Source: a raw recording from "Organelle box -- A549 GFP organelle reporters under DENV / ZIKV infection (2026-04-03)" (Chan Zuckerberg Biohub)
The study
Live A549 human lung adenocarcinoma cells, each well carrying one GFP-tagged organelle marker (six in all), were imaged in 3D every 6 h on a spinning-disk confocal. There were four conditions: two uninfected replicate wells, Dengue virus and Zika virus. The collection lets an organelle marker and label-free cell appearance be compared across these conditions over time.

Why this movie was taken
It is one uninfected control field, from well A3; other fields with this marker come from A3, control well B3, Dengue well C3 and Zika well D3. Left panel: GFP-tagged PNPLA2, a lipid droplet marker, as a maximum projection that may not span the whole cell depth (gamma 0.7; the brightest parts can saturate). Right panel: label-free phase of the same field, one plane. Scale 0.352 µm per pixel. Four frames, at 0, 6, 12 and 18 h after the first; cells can move, divide or detach unseen between them. Contrast is fixed across the listed movies, with no correction for bleaching, drift or focus. Virtual-stain channels are not shown. The field was not chosen for what it shows and may be uneventful.

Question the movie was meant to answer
Without virus, what do the PNPLA2 signal and the cells' number, shape and position do over 18 h, if anything, as a baseline for the infected wells?

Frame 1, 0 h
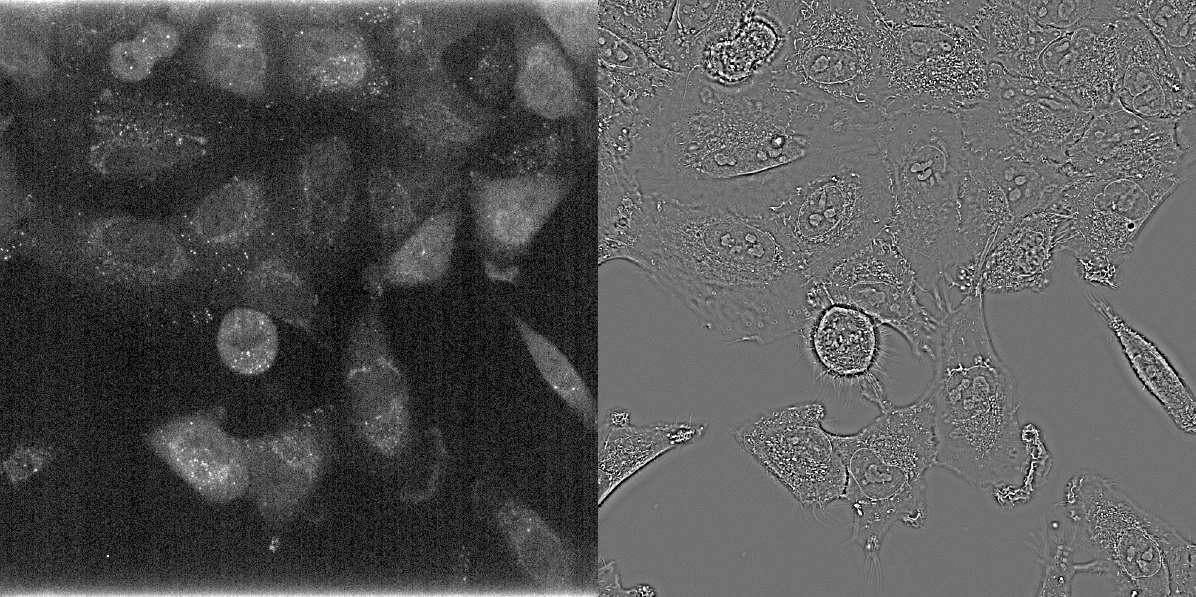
These A549 cells are a carcinoma line derived from lung epithelium, growing here as a loose sheet with open substrate (about a quarter of the field) beside it, and each can spread, crawl and divide. The tag is on PNPLA2 (ATGL), the lipase that takes the first fatty acid off stored triglyceride. In other work it reaches droplets from ER membranes (PMC3138737), though a cytosolic pool is also reported, and there it meets its activator ABHD5 and its inhibitor G0S2 (PMC7316345), so droplet fat is released for membranes or mitochondrial oxidation. Flaviviruses exploit droplets and their lipids, so this uninfected field sets the baseline.

Most cells hold PNPLA2 as a weak cytoplasmic haze with small puncta, probably lipase on small droplets, though no droplet dye confirms it. Brightness differs widely between neighbours, through expression or cell thickness. One spread cell also has short PNPLA2 streaks capping its nucleus. They follow a chain of refractile granules, so clustered droplets are likely, with Golgi or ER membrane as alternatives. The same cell ends at the gap in a thick, folded margin with faint PNPLA2 haze, probably a ruffling lamella.

Flat cells with clear nuclei and nucleoli are in interphase. At the gap's edge, one cell has rounded up on fine retraction fibres, with puncta in its periphery and a dimmer middle, probably where mitotic chromosomes exclude the protein. A two-lobed round body in the sheet is probably finishing division. A lone spindle-shaped cell in the gap looks polarised, perhaps migrating.

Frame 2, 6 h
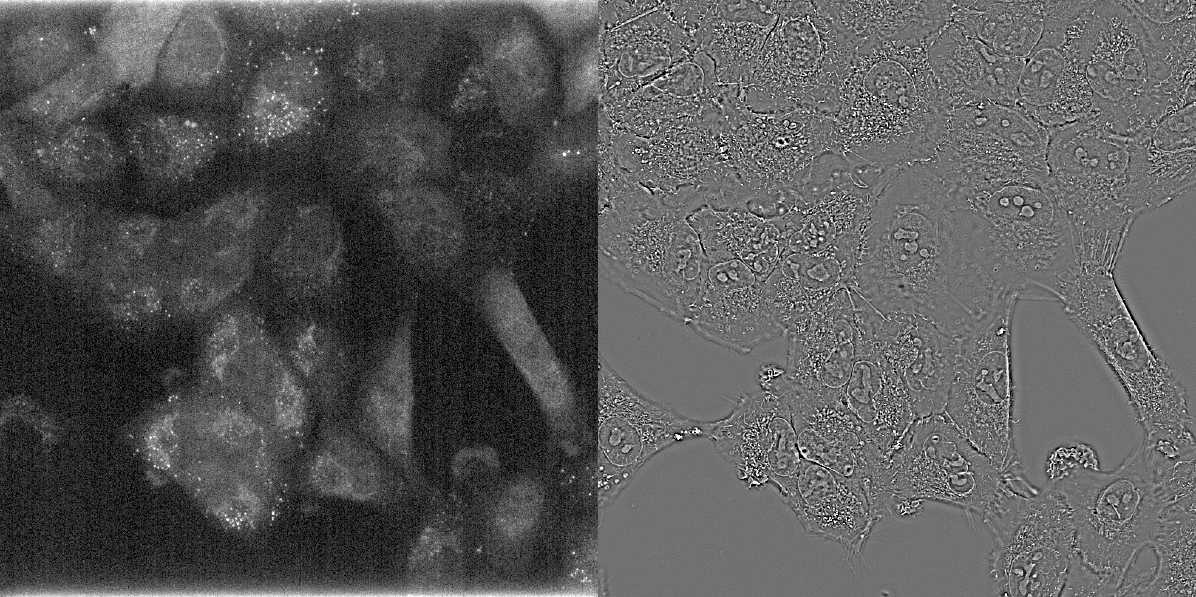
The sheet is closing up, probably by both division and crawling, as a healthy, subconfluent epithelial line would, and bare substrate falls from about 27% to 17% of the field. The rounded cell at the gap's edge and the two-lobed body are both gone. Flattened interphase cells with clear nucleoli occupy both sites, consistent with completed division and respreading, although the 6 h step hides cytokinesis and daughters cannot be matched with certainty. Where the rounded cell stood, small cells now pack together and extend the sheet into the gap. A cell across the gap touches this cluster through a thin process, which already divides the lower gap in two. On the other side, an elongated cell, probably the earlier spindle-shaped one, links the sheet to cells beyond and encloses a pocket of bare substrate. Into that pocket a flat cell pushes a folded, granular margin with faint PNPLA2 haze, probably a ruffling lamella; in other cells such ruffles accompany migration (PMC3817791).

PNPLA2 remains uneven. Abundant puncta fill one cell within the sheet and several in the new cluster, while the bridging cell shows mainly diffuse signal. One cell at the field's edge carries a haze roughly three times the field's median and had no match there at 0 h, so it probably moved in. More lipase on droplets is one possible reading of the puncta, but expression, cell thickness and altered cell positions could also explain them, so uninfected cells already vary widely.

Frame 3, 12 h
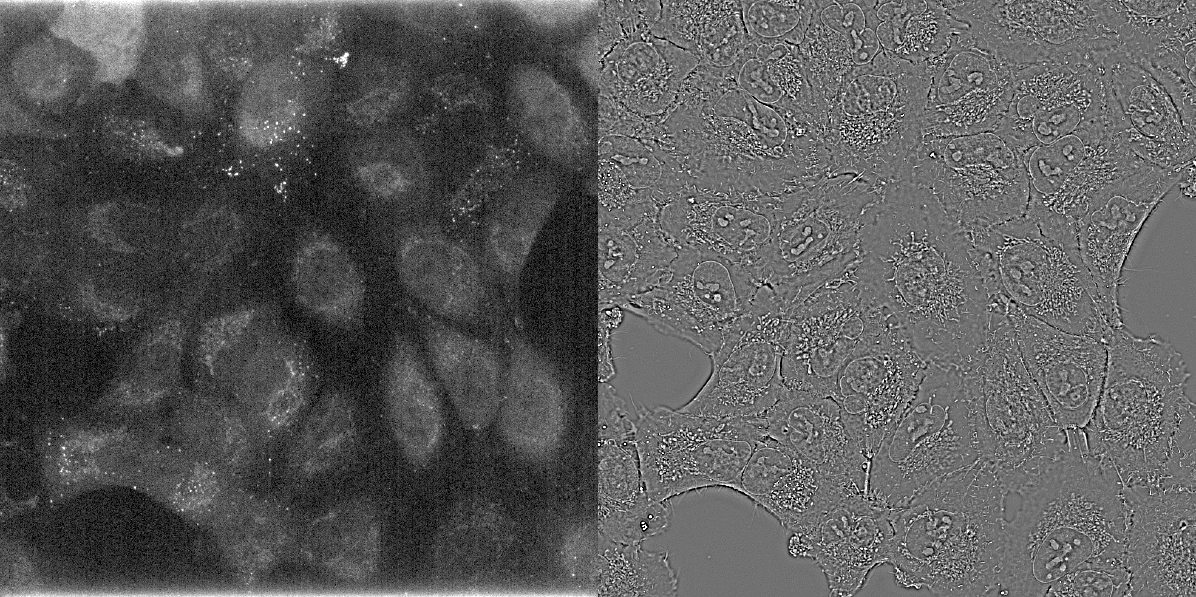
The sheet is sealing most of its gaps by cells spreading and crawling into free substrate, which drops from about 17% to 6% of the field. Several cells now lie side by side in the pocket beside the former bridging cell. A wedge-shaped cell between them tapers to a few short, straight strands, probably retraction fibres. The gap beyond the bridging cell has shrunk only slightly. The packed cluster has loosened into flatter cells, and the thin bridge across the lower gap has become a broad band of cells between two smaller spaces. Smooth, inward-curving edges suggest tension along their margins, probably actomyosin pulling between adhesions. Divisions or arrivals from outside the field may have added cells, but none is clearly rounded for mitosis. The folded margin that reached into the pocket is gone, as expected once a ruffling lamella spreads or meets neighbours.

PNPLA2 is now mainly diffuse in the cells filling the pocket. In the former cluster the bright puncta are about as numerous as before but lie over some 40% more cell area, and across the field their density falls by about a fifth while the haze stays steady. Flattening that spreads the droplets out would explain this; less lipase on droplets, focus and cell exchange remain possible. Puncta persist in some cells, including a short row along a narrow, refractile cell border, perhaps in a thin process.

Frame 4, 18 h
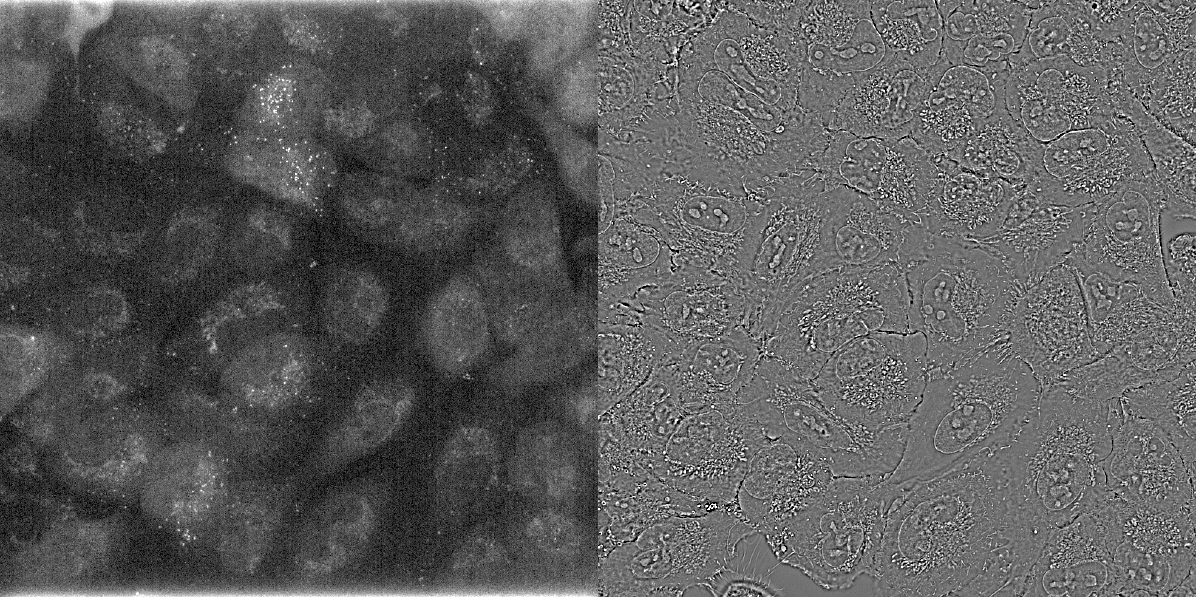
The A549 sheet has become nearly confluent, with cells spreading and crawling until their margins meet and only a percent or two of the substrate still bare. Cells now fill the gap on one side. In the small remnant of the lower gap, a cell cut by the field's edge has a thick, smoothly curved margin and a fan of fine fibres, the look of the rounded cell at 0 h. It has probably rounded up for mitosis and hangs on retraction fibres, so the cells still seem to be cycling in a crowded layer, although its chromosomes lie out of view. The opposite gap is a narrow space with a thick-edged cell in it. Cell number has probably risen through division, though arrivals from outside also contribute. Most cells are flat with clear nucleoli, so no widespread death or detachment is evident.

PNPLA2 haze and the density of bright puncta are unchanged overall since 12 h, but they are shared unevenly. Two adjacent cells now carry a strong haze and many bright puncta where one similarly bright cell, with a single nucleus, lay at 12 h. They may be sisters that inherited its lipase and droplets, but the division was not seen. Nearby cells remain mostly diffuse. Thus uninfected wells already combine increasing crowding with large cell-to-cell PNPLA2 differences, and a viral effect would need comparison across many cells at similar density.

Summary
A549 cells keep cycling and moving until neighbours take up the free substrate, while PNPLA2 (ATGL), known from other work to act at droplet surfaces, probably divides between a diffuse pool and puncta on droplets. At 0 h the cells form a loose sheet beside open substrate. One cell has rounded on retraction fibres, a two-lobed body is probably finishing division, and a spread cell ends at the gap in a folded, probably ruffling margin. By 6 h flattened cells occupy both sites and a puncta-rich cluster extends the sheet, while an elongated cell borders a bare pocket into which another folded margin reaches. By 12 h cells have filled most of that pocket and the cluster has flattened, leaving gaps with smooth, inward-curving edges that suggest contractile tension. By 18 h the layer is nearly confluent, yet a cell at the field's edge has again rounded on retraction fibres. Throughout, PNPLA2 differs more between neighbours than between times. Some cells hold mainly haze and others many puncta, and a closely apposed puncta-rich pair stands out at 18 h.

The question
The movie answers partly. Without virus, cell number rises, by hand count of nuclei from about 35 to about 50 including partial cells, and bare substrate falls from about 27% to 17%, 6% and then a percent or two. Division probably drives much of this, although cells also cross the field's edge and no daughter pair was followed through cytokinesis. Rounded and spindle-shaped cells at 0 h give way to mostly flat, closely packed cells at 12 and 18 h, with one rounded cell at 18 h and no widespread death. Mean PNPLA2 haze over the cells hardly changes. Bright puncta stay about equally numerous in the field while cells cover more ground, so their density falls by about a fifth. Three other uninfected fields, from this well and the second control well, show the same direction more strongly, by roughly 40 to 70%. Spreading, crowding or focus could cause this, and it must be allowed for before any loss of puncta in infected wells is credited to virus. Four frames, uncertain cell identities and fields from two wells cannot set a normal range.

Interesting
1. Two adjacent cells share bright haze and many puncta at 18 h, where one similar cell with a single nucleus lay at 12 h. Sisters may inherit lipase and droplets. Moderate to low confidence; imaging every 10 minutes with lineage tracking would test whether sisters match better than unrelated neighbours.

2. Most cells contain many phase granules but far fewer PNPLA2 puncta, clearly at 12 and 18 h. Many granules may be lysosomes, mitochondria or droplets without detectable lipase. The mismatch is fairly certain, its cause is not, since phase shows one plane and weak puncta may be missed; at 0 h one perinuclear granule chain does carry PNPLA2. Droplet and organelle dyes, with matched z-planes, would separate these.

3. Several cells filling the pocket at 12 h have PNPLA2 haze over the nuclear region as well as around it. Cytoplasm above or below the nucleus is likeliest; nuclear protein or cleaved GFP is possible. Low confidence; single z-slices with a nuclear stain, and a blot for free GFP, would decide.

